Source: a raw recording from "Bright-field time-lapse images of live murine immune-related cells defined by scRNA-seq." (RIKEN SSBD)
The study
The depositors filmed single live mouse cells, isolated them with an automated cell picker and profiled them by single-cell RNA sequencing, which gave each cell its type. One set covers three cell lines (T cell, leukemia, hematopoietic progenitor), the other primary blood mononuclear cells.

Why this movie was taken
It is one of many recordings pairing a cell's appearance over time with its sequenced type; it was not chosen for any event and may be uneventful. This cell was assigned to the leukemia line; the file name suggests the three lines were imaged as a mixture. No treatment or control is recorded; medium, temperature and substrate are unknown. Greyscale bright field, one focal plane, 20x objective: brightness is optical contrast and depends on focus, with no reporter. 30 frames, 1 min apart, 0 to 29 min. The field is a 32 x 32 µm crop, enlarged 4x to 0.08 µm per pixel, so fine detail is limited. It appears re-centred on the cell in each frame (inferred), so travel across the dish cannot be read. Any other cell in view is of unknown type.

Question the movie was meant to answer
What do this cell's shape, outline and internal texture look like over 29 min, and do they change?

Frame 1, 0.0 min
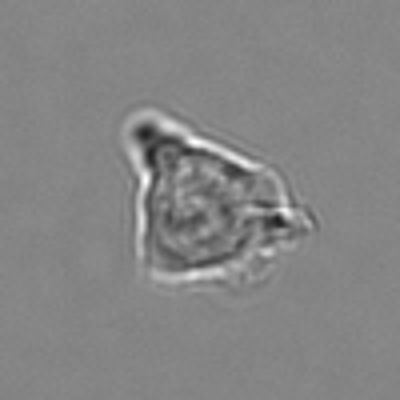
This is a single living mouse cell whose sequenced RNA assigned it to the leukemia line, filmed unlabelled so that its appearance can be paired with its transcriptome. Like other blood-derived cells, it should carry a large nucleus in a thin layer of cytoplasm, bounded by a membrane over an actin-myosin cortex. In leukocytes generally, cortical tension rounds the cell, while local actin assembly pushes out lamellae and adhesion holds them in place; shape reports the balance among these, and can change within a minute. The recording asks how stable outline and texture are over 29 minutes, with no treatment applied that we know of.

At the start the cell is not rounded but spread and angular, about 15 µm across its longest span. Nearly straight edges run between its corners, as expected if a tense cortex is stretched between anchored points, though adhesion itself is not visible. One corner is a thick, blunt protrusion with a small ring-like body at its base, possibly a vesicle or vacuole. The opposite side thins into a low-contrast, folded margin, probably a ruffling lamella. The mottled rounded interior is probably mostly nucleus with overlying organelles. The continuous outline and absence of obvious blebbing suggest an intact cell; which end leads, if either, cannot be judged yet.

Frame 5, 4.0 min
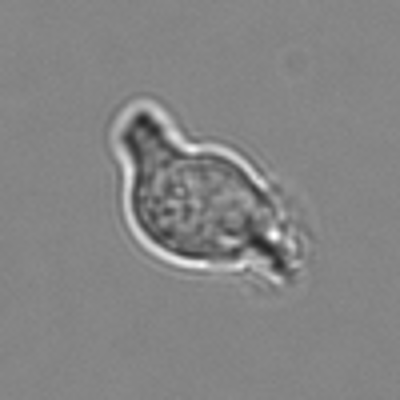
The cell is sustaining a two-ended polarity while rebuilding its edge every minute. The blunt protrusion persists throughout, though it swings, lengthens and narrows, while thin folds stay on roughly the opposite side. In migrating leukocytes, a knob like this is typically a uropod, a rear held narrow by RhoA-driven myosin contraction, and ruffles mark a front where Rac and Arp2/3 build branched actin. That is the likeliest reading here, but re-centring hides any travel.

The front turns over fastest: a spike with folds at 1 min gives way to a broad, faint lamella crossed by a straight ridge at 2 min, then a ridge over a more compact body at 3 min. By 4 min the cell is pear-shaped, with a small ruffle cluster left. Probably the lamella folded back where it failed to adhere, while cortical tension rounded the body. The corners I linked to anchorage vanished within minutes, so any such attachment was brief. The ring-like body is no longer identifiable.

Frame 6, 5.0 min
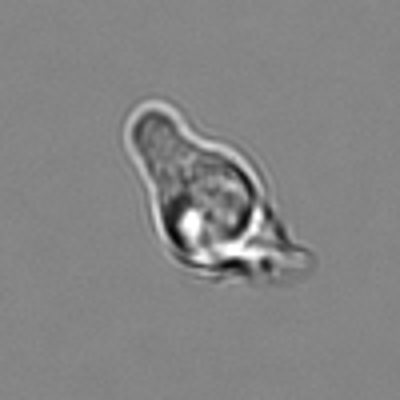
The cell is rebuilding its front: the ruffle cluster left at 4 min has given way to a thin, faint-edged sheet reaching out beside the body, with a straight fold along one side. Renewed Arp2/3-driven actin assembly probably pushes it out, so the earlier collapse was one turn of a protrusion-retraction cycle and not a loss of polarity.

Behind the sheet, a rounded mass now stands out within the body, bordered by strong light and dark bands. This is probably the nucleus-filled bulk meeting much thinner cytoplasm. The intense bright patch on its flank could be a membrane fold or a vacuole; a local height or focus change could exaggerate both.

At the opposite end the knob persists, but its neck has widened and its dark-spotted tip has become smooth and rounded. Cytoplasm has probably flowed into it as local constriction eased, which slightly weakens the tightly contracted uropod reading while leaving the two-ended axis intact.

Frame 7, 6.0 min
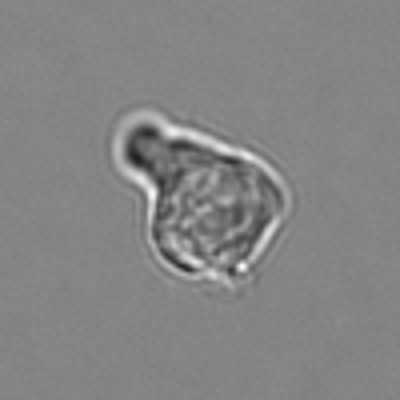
The cell has contracted sharply: within a minute it has lost about 2 µm of length, taken in or filled its front sheet and become broader. Only a small faint fringe and a bright bead, probably a remnant fold, remain at the front, beside a nearly straight edge that suggests cortex under tension. Either the sheet retracted as its actin disassembled, or cytoplasm advanced into it; re-centring hides which, though the shortening means that at least one end drew in toward the other.

The strong bands around the rounded mass and the intense patch have gone, leaving fine mottling across the body. Such quick loss favours a transient fold or steep surface over a lasting vacuole, though a focus change could contribute.

At the opposite end, the knob has shortened and regained a dark-rimmed, rounded tip. Renewed myosin contraction probably squeezed cytoplasm back into the body, which would help to widen it. This restores some support for the uropod reading: its widening at 5 min was temporary.

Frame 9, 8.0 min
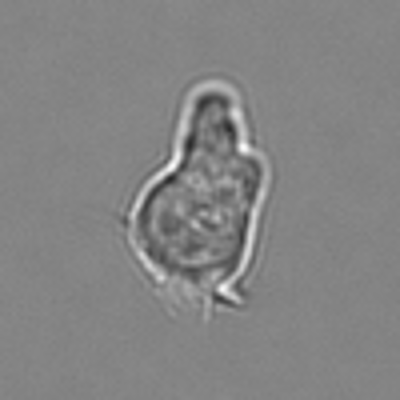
The cell briefly runs two competing ruffling zones, then settles back to one front opposite the knob. At 7 min the body is a smoother oval, its old front has gathered into a sharp, steep fold, and a second faint ruffle appears on the flank next to the knob. By 8 min that flank is a smooth shoulder, while the original front has opened into a thin fan with fine ridges and a hooked fold at one corner. Competition for Rac activity or membrane, or rising tension, could suppress the extra site; none is visible directly.

The knob has swung into line with this front and lengthened, with mottled contents instead of a uniformly dark core. Cytoplasm has probably entered it again, or the rear lags as the body is pulled forward. A rounded mass, probably the nucleus, ends in a clear arc behind the fan, as expected where a lamella excludes bulky organelles. The uropod-like reading holds, though without visible travel the knob's role remains inferred.

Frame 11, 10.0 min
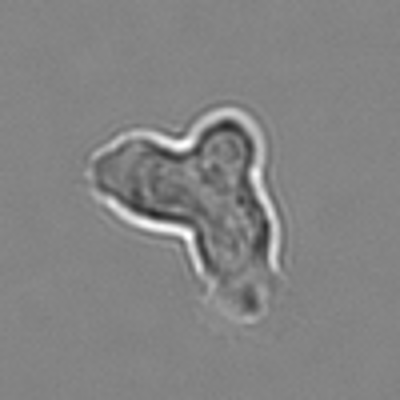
The cell has split its protrusive activity between two fronts, so the single front I said it had settled into at 8 min was only a pause. At 9 min one thick, blunt lobe and one thin, ruffled sheet extend from separate sides. By 10 min the cell is three-armed: the knob, a thick tapering arm, and an arm ending in a faint, thin sheet. Matching texture suggests these are the same two fronts, turned about the knob, but one-minute sampling leaves this uncertain. Two Rac-Arp2/3 zones probably coexist; in other leukocytes such splitting often precedes a turn, as one branch wins.

The knob broadened into the body at 9 min, then became a short, rounded dome, as if contraction there relaxed and partly returned. It holds a ring-like body, perhaps a vesicle, not traceable to the earlier one. The rounded central mass is no longer distinct; a soft nucleus has probably deformed as the body narrowed into arms.

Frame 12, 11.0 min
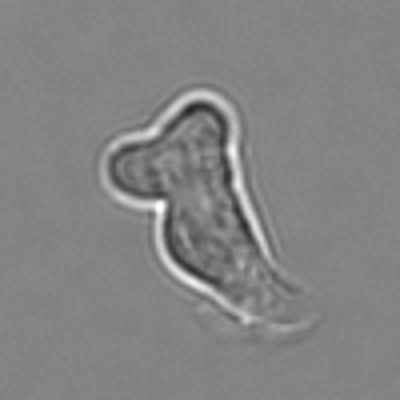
The cell has probably resolved its split in favour of the thin-sheeted front, as expected when one branch wins. That arm is now the broadest and longest, ending in a faint lamella bounded by a curved fold, and the cell spans about 20 µm from knob to sheet, up from about 17. The thick arm has shrunk to a short stub, and its tip, weakly outlined at 10 min, now has an even, strong dark rim, suggesting a thin edge replaced by a rounded, contracting one.

Rac-Arp2/3 activity probably persisted at the sheet while myosin emptied the losing arm. Mottled cytoplasm now fills the winning arm almost to the sheet's base, consistent with flow into it, perhaps carrying the nucleus, which is still not distinct.

The knob has become a broader, tapered corner without its ring-like body. Since the stub holds a faint arc and dark spot, the knob could instead have swung into the stub's position, so which is the true rear is uncertain.

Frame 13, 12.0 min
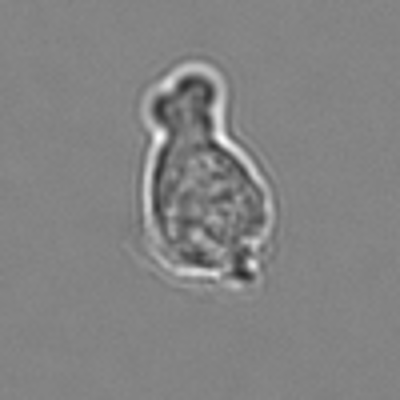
The cell has completed the choice of front that began at 11 min: its bulk now lies on the sheeted side, and both the stub and the tapered corner have been drawn into one narrow rear. That rear is a stalk with a neck about 4 µm wide and a two-lobed, dark-rimmed tip, the smaller lobe probably being the remnant stub. Which one was the true rear, left open in my last note, now matters less, since the two appear to have merged. RhoA-driven myosin contraction probably squeezed both, pushing cytoplasm forward and strengthening the uropod reading.

The body ahead has swollen to about 10 µm wide, with coarse mottling up to the neck, so the nucleus and organelles have probably moved in, although no nuclear border is distinct. The long thin sheet is gone, leaving a compact, high-contrast fold at one corner and a faint fringe at the other. It either collapsed or was filled by advancing cytoplasm; the cell's shortening to about 18 µm fits front retraction, rear retraction or both.

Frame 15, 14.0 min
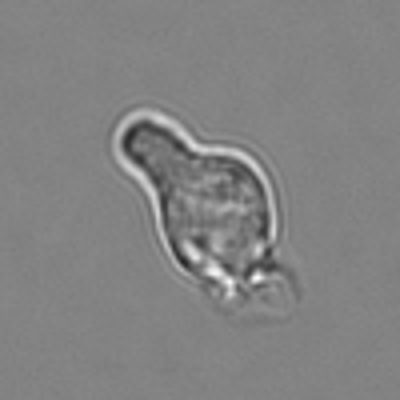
The cell is consolidating its single axis while renewing its front. The rear's two-lobed tip had become one smooth, dark-rimmed dome by 13 min, so the small remnant lobe was absorbed, as a contracting rear would do. That dome, briefly set off from the body by a dark line, has now swung to one side and lengthened, with a neck still about 4 µm wide that opens smoothly into the body. RhoA-driven contraction is probably holding the neck while cytoplasm moves through it.

At the front, the compact fold and fringe gave way at 13 min to a tapered end with long ridges and faint, thin side margins, and now to a small thin fan. Arp2/3-driven actin probably rebuilt this lamella. Bright folds converge at its base, where the mottled bulk stops, consistent with the nucleus and larger organelles being held back. The body's sides have regained a strong, even rim, suggesting that it thickened and rounded as protrusion narrowed to one corner. Travel remains hidden.

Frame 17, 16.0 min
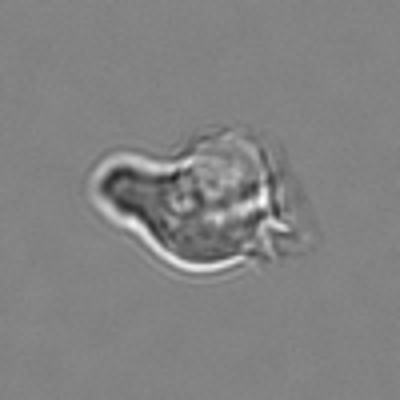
The cell is redirecting its protrusion, first widening its front and then shifting it onto one flank, so the narrowing to one corner at 14 min was brief. At 15 min the small fan had become a broad, ruffled edge with thin spikes, and the body flared into a wedge. Now one flank, strongly rimmed two minutes ago, is a faint-edged, spread margin, while the opposite flank, which carried a faint fringe at 15 min, has a smooth, bright rim again. Rac-Arp2/3 activity probably spread along the edge and persisted on one side, while cortical tension rounded the other.

The rear knob has swung round by roughly 30° to stay about opposite the front, and still has a narrow neck and dark rim, supporting the uropod reading. Whether the cell also turns its path is hidden by re-centring.

Pleats and a thin sheet remain at the front. They may be folded lamella or several free-standing sheets side by side: neutrophil-like cells build such Arp2/3-dependent lamellae, sometimes interleaved into rosettes [PMC5614560]. A bright band running back into the body is probably a membrane fold or furrow between thick and thin regions. A ring-like body now lies near the neck, perhaps a vesicle; no link to earlier ones can be shown.

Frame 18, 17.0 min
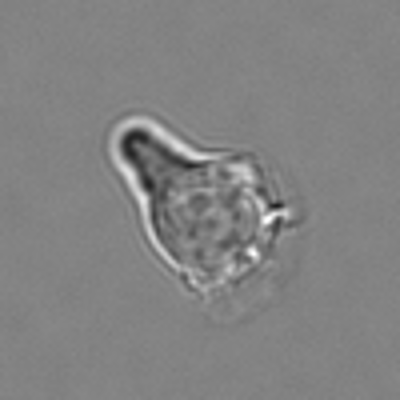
The cell has brought its front back into line with the rear: the spread flank seen at 16 min has been drawn in, and a very faint, broad lamella now fans out opposite the knob. The shift onto the flank was therefore brief. That flank has not fully rounded, for a smooth, bright rim has returned only next to the knob, while its forward half stays thin-edged with bright patches. Rac-Arp2/3 activity has probably waned on that flank and persisted at the far end. The pleats have been reduced to one short, high-contrast projection, probably a standing membrane fold.

The knob has swung back by about 30° and now tapers into the body like a cone instead of through a distinct neck, with its dark tip retained, as if cytoplasm was squeezed forward while the rear stayed contracted. The bright band across the body has gone, favouring a transient fold or furrow. Concentric arcs now outline a rounded mass about 9 µm across, probably the nucleus, which stops behind the lamella. The ring-like body is no longer identifiable.

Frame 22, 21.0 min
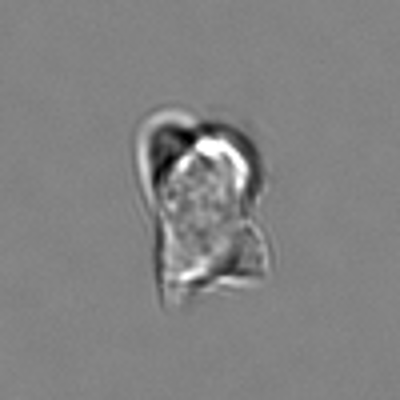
The cell has run another contraction-and-respreading cycle, keeping its rear while rebuilding its front. It starts in the body: at 18 min a smooth, bright rim closes around most of it and the lamella gathers into a folded band with a faint fringe, probably as cortical myosin tension exceeded adhesion. The whole cell does not shorten yet, because the knob lengthens. A pale, rounded lobe swells beside the knob at 19 min, either a pressure-driven bleb or a second lamella, while a faint sheet still fringes the front. Shortening follows by 20 min, when the cell is about 15 µm long, the lobe has given way to strong folds on that flank, and the front has become a straight-edged sheet. By 21 min the front is square-ended and pleated with a small fan at one corner, probably new Arp2/3-built actin held taut between corners.

The knob has shortened into a dome pressed against the body, so the rear probably contracted as cytoplasm moved forward. From 20 min the body's bright inner arc reverses the knob's rim contrast, suggesting the two lie at different heights; a raised knob would fit a uropod. Cell length has fallen from about 19 µm at 17 min to 16 µm.

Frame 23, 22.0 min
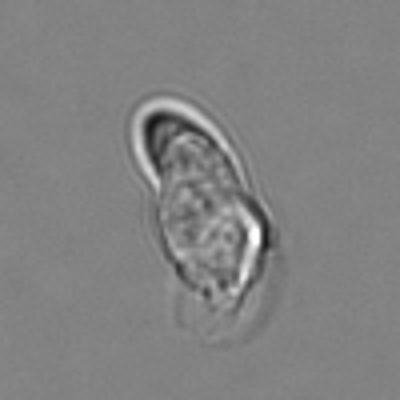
The cell has straightened into a single streamlined axis and reopened a broad front, completing the respreading that began from the rounded state. The square, pleated front has given way to a thin, rounded lamella with faint folds, probably as new Arp2/3-built actin pushed out between the former corners. Mottled cytoplasm stops at its base among small dark spots, so the bulkier contents are still held back. From rear to lamella the cell has lengthened to about 19 µm.

The knob is no longer a separate dome: it and the adjoining shoulder now form one smooth, dark-rimmed cap, with mottling close behind the tip. Local constriction has probably eased, letting cytoplasm or the nucleus fill the rear. The raised-rear reading still fits, because the cap's rim contrast now extends along much of the rear half and reverses further forward. An angular, bright-and-dark band on one front flank is probably a steep fold or bulge; whether it derives from the earlier shoulder is unclear.

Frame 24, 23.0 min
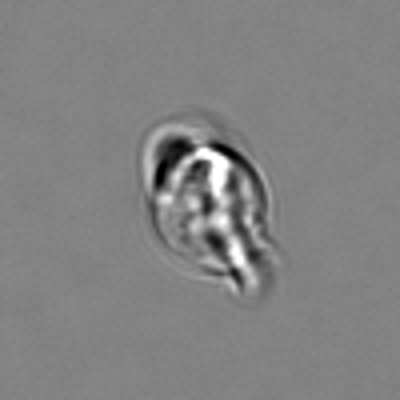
The cell has abruptly contracted again, losing its streamlined shape within a minute and shortening by more than it did between 19 and 20 min. It goes from about 19 to 15 µm and its body becomes a compact oval. The broad lamella has collapsed into a narrow, pleated projection with one strong ridge, probably because its actin disassembled or lost its hold while cortical myosin tension pulled the membrane in. Membrane released by that collapse would gather into folds, which fits the ridge and the bright band running back into the body. Fine mottling has given way to coarse light and dark patches, so the cell has probably thickened, though a focus shift could exaggerate this.

At the rear, the smooth cap has separated again into a short, dark dome set off by a bright arc, so the constriction that eased at 22 min has probably returned. The dome and body still have opposite rim contrast, consistent with different heights. The two-ended axis survives the contraction, which favours a cycle within a polarized cell over loss of polarity.

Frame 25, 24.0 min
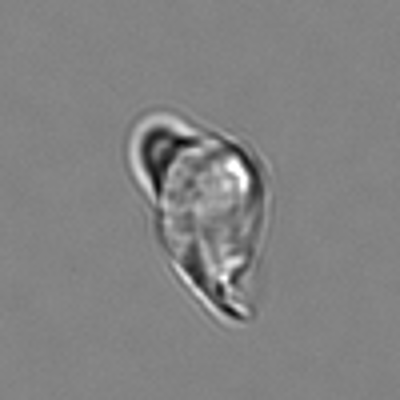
The cell is relaxing from its contraction and re-elongating, again within about a minute, though without a broad lamella so far. It has stretched from about 15 to 18 µm, and the compact oval is now a teardrop tapering to a hooked tip. One side of that tip has a smooth, nearly straight, high-contrast edge, while short folds gather on the other. Membrane there is probably drawn taut along one side, by new actin growth or a lingering attachment, and still slack on the other.

Fine mottling has replaced the coarse patches, and the bright band has shrunk to a patch beneath one flank, so much of the folding has probably smoothed out as the cell lengthened, although focus could contribute. A rounded, mottled mass, probably the nucleus, fills the body behind the taper.

The rear dome has enlarged into a dark-rimmed cap with a faint inner arc. Its sides merge more smoothly with the body, suggesting that cytoplasm entered as constriction partly eased. The axis persists, supporting the cyclic reading.

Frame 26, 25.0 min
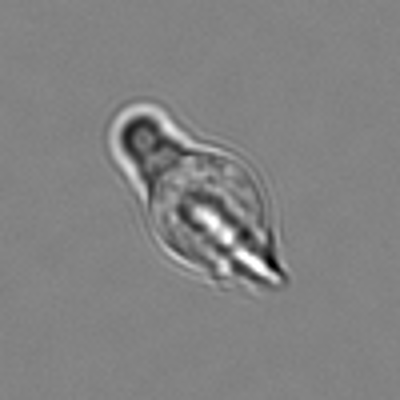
The cell is partitioning itself again into a narrow rear and a rounded body, so the relaxation at 24 min has not led to a respread front. The broad rear cap has become a stalk about 4 µm wide with a rounded, dark-rimmed tip. RhoA-driven myosin contraction probably narrowed it and pushed cytoplasm into the body, which is now nearly circular behind the front. Overall length is about unchanged, so the longer rear offsets a shorter front. The stalk contains a ring-like body, perhaps a vesicle, but no continuity with earlier ones can be shown.

At the front, the taut edge and hooked tip have given way to one pointed ridge that continues as a bright, dark-bordered band to mid-body. The lamella's membrane has probably buckled into a longitudinal fold or furrow as cortical tension rounded the cell, although focus may exaggerate its contrast. The flank's bright patch has gone, again favouring a transient surface feature over a lasting organelle.

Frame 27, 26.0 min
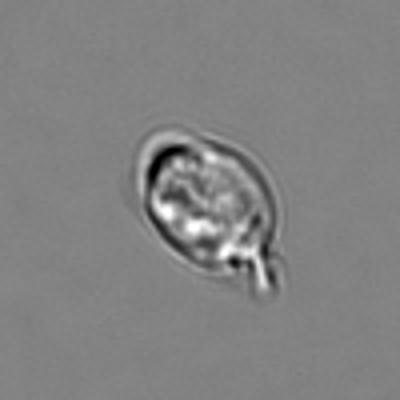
The cell has contracted as a whole once more, as it did at 20 and 23 min, shortening from about 18.5 to 15 µm within a minute. This time the rear gives way most: the narrow stalk has become a broad, dark-rimmed cap on an oval body. Myosin contraction probably drove the stalk's contents into the body, although the stalk could instead have tilted up or tucked against it, which one focal plane cannot separate. Its ring-like body is no longer identifiable.

At the front, the pointed ridge has shrunk to a thin, bent spike, probably folded lamella membrane or a strand held by a lingering attachment. The long band has broken into bright patches along one flank, supporting a transient fold or furrow. Coarser texture and a strong dark rim around most of the body fit thickening and rounding, though a focus shift could contribute. The last three contractions are about 3 min apart, but an earlier one at 6 min stands alone, so irregular bursts remain at least as likely as a regular rhythm. The two-ended axis is still recognizable.

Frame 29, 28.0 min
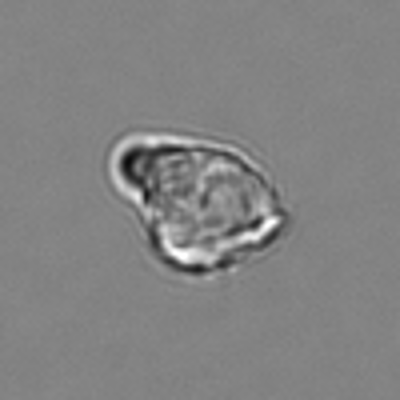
The cell is widening its front without re-elongating, so recovery from the contraction at 26 min differs from the earlier stretching at 24 min. By 27 min the spike has gone and the oval body has flared, with a bright, dark-edged ridge about 10 µm long running along the front to a pointed corner. This is probably lamella membrane folded or thickened into a rim by cortical tension as new actin spread the edge. The ridge persists at 28 min but is kinked, and the cell still spans only about 14 to 15 µm.

A very faint sheet on the flank beside the knob's neck at 27 min is gone a minute later, consistent with a second Rac-Arp2/3 front that failed to establish itself.

The rear has re-formed from the broad cap as a dark-rimmed dome, then leaned outward and merged smoothly with one flank. Arcs now outline a rounded structure about 5 µm wide near the front corner, perhaps part of the nucleus or a vacuole; it is smaller than the 9 µm mass at 17 min, so the two cannot be equated.

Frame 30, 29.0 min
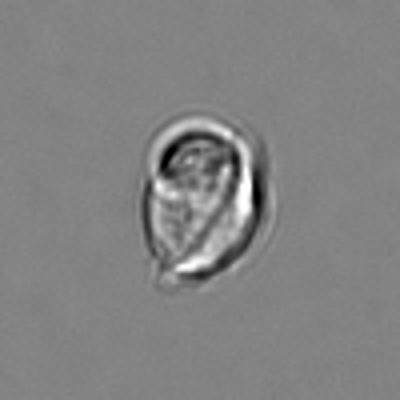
The cell ends the movie compact, having rounded up further instead of respreading. The kinked front ridge has given way to a smooth, steep-edged flap along one flank, divided from the mottled body by a straight crease running from rear to front tip. Lamella membrane has probably folded or swept back along that side, under cortical tension, although a thick lateral lobe would look similar. Only a faint tab about 2 µm wide remains at the tip, either new Arp2/3-built protrusion or a retracting remnant.

The rear dome has broadened to a cap about 7 µm wide with mottled contents, so cytoplasm, and perhaps the nucleus, has probably entered it. Its rim contrast still opposes the body's, fitting a raised rear. The 5 µm rounded structure is no longer identifiable, so its identity stays open.

Over 29 min, outline and texture changed nearly every minute while a two-ended organization kept returning. That supports a living, polarized, amoeboid cell, but migration and the molecular roles remain inferred.

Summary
This cell behaves as an amoeboid cell that keeps a two-ended organization while remaking its shape nearly every minute. A thick, dark-rimmed knob, probably a myosin-contracted uropod, lies roughly opposite a thin, ruffling front, probably built by Rac and Arp2/3. None of these molecules is visible, and their roles come from work on other leukocytes. The knob swings but stays within a sector of about 100° in the image, so the axis is more lasting than any shape.

The cell starts spread and angular (0 min), then repeatedly extends and loses thin sheets (1 to 8 min), with a sharp shortening at 6 min. It splits into two fronts at 9 to 10 min. By 12 min its bulk lies on the sheeted side, and the other arm has apparently merged into a narrow rear. It re-forms its front at 13 to 17 min, with a brief shift onto one flank at 16 min. Its body rounds at 18 min, but the whole cell shortens only by 20 min. It respreads by 22 min and contracts again at 23 and 26 min. It re-elongates at 24 min, but regains no broad lamella at its front after 22 min; a faint sheet beside the knob's neck at 27 min lasts under two minutes. It ends compact at about 14 µm, down from about 20 µm at 11 min.

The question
The movie answers the question clearly for outline and only partly for internal texture. The outline changes continually: angular at 0 min, three-armed at 10, knobbed and pleated at 16, teardrop-shaped at 24 and compact with a flank flap at 29. No shape lasts, but a knob or cap opposite a thinner end keeps returning.

Texture is mottled throughout, alternating between fine and coarse, with short-lived ring-like bodies and bright bands. Coarse, high-contrast texture is commonest from 20 min, when much of the outline also reverses its rim contrast, so focus or cell height probably explains part of it, and texture changes cannot be assigned firmly to organelles. A rounded mass, probably the nucleus, is distinct only at times, as at 17 min. One cell cannot show whether these features are typical of the leukemia line: of three other cells of this line, one is similarly elongated and changeable, one stays round, and one is mostly round with brief protrusions.

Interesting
1. The cell shortens sharply at 6, 20, 23 and 26 min, and again less strongly at 29, ending without a broad lamella. The late events are about 3 min apart, but no regular rhythm can be shown. They could reflect bursts of RhoA-myosin activity, or weakening adhesion or imaging stress late in the recording, although another leukemia-line cell filmed at the same rate still elongates at 28 min. I am confident of the shape changes, not the cause. Longer filming at varied light doses, a myosin reporter and blebbistatin would test this.

2. The cell forms two fronts at 9 to 10 min, and one has become dominant by 12 min. The fronts may compete through tension or for Rac activity: in neutrophil-like cells, rival fronts are resolved through mechanical stretching, and myosin gathers at the loser after the decision [PMC10150694]. I am fairly sure of the splitting, but less sure of each arm's identity at one-minute sampling. Faster imaging with a Rac biosensor and a membrane-tension probe, with stage coordinates kept, would show whether splitting precedes turning.

3. The rear and much of the body have opposite rim contrast from about 20 min, but matching rims at 10 min; before 16 min such reversal is local. The cell may have tilted, with its rear raised, or focus may have shifted across a sloping cell. Another leukemia-line cell shows the same reversal when its body rounds up beside a dark knob, so a thicker, rounder body could also produce it. My confidence in a true tilt is low to moderate. Z-stacks with a membrane dye, and interference reflection imaging of adhesion, would decide.

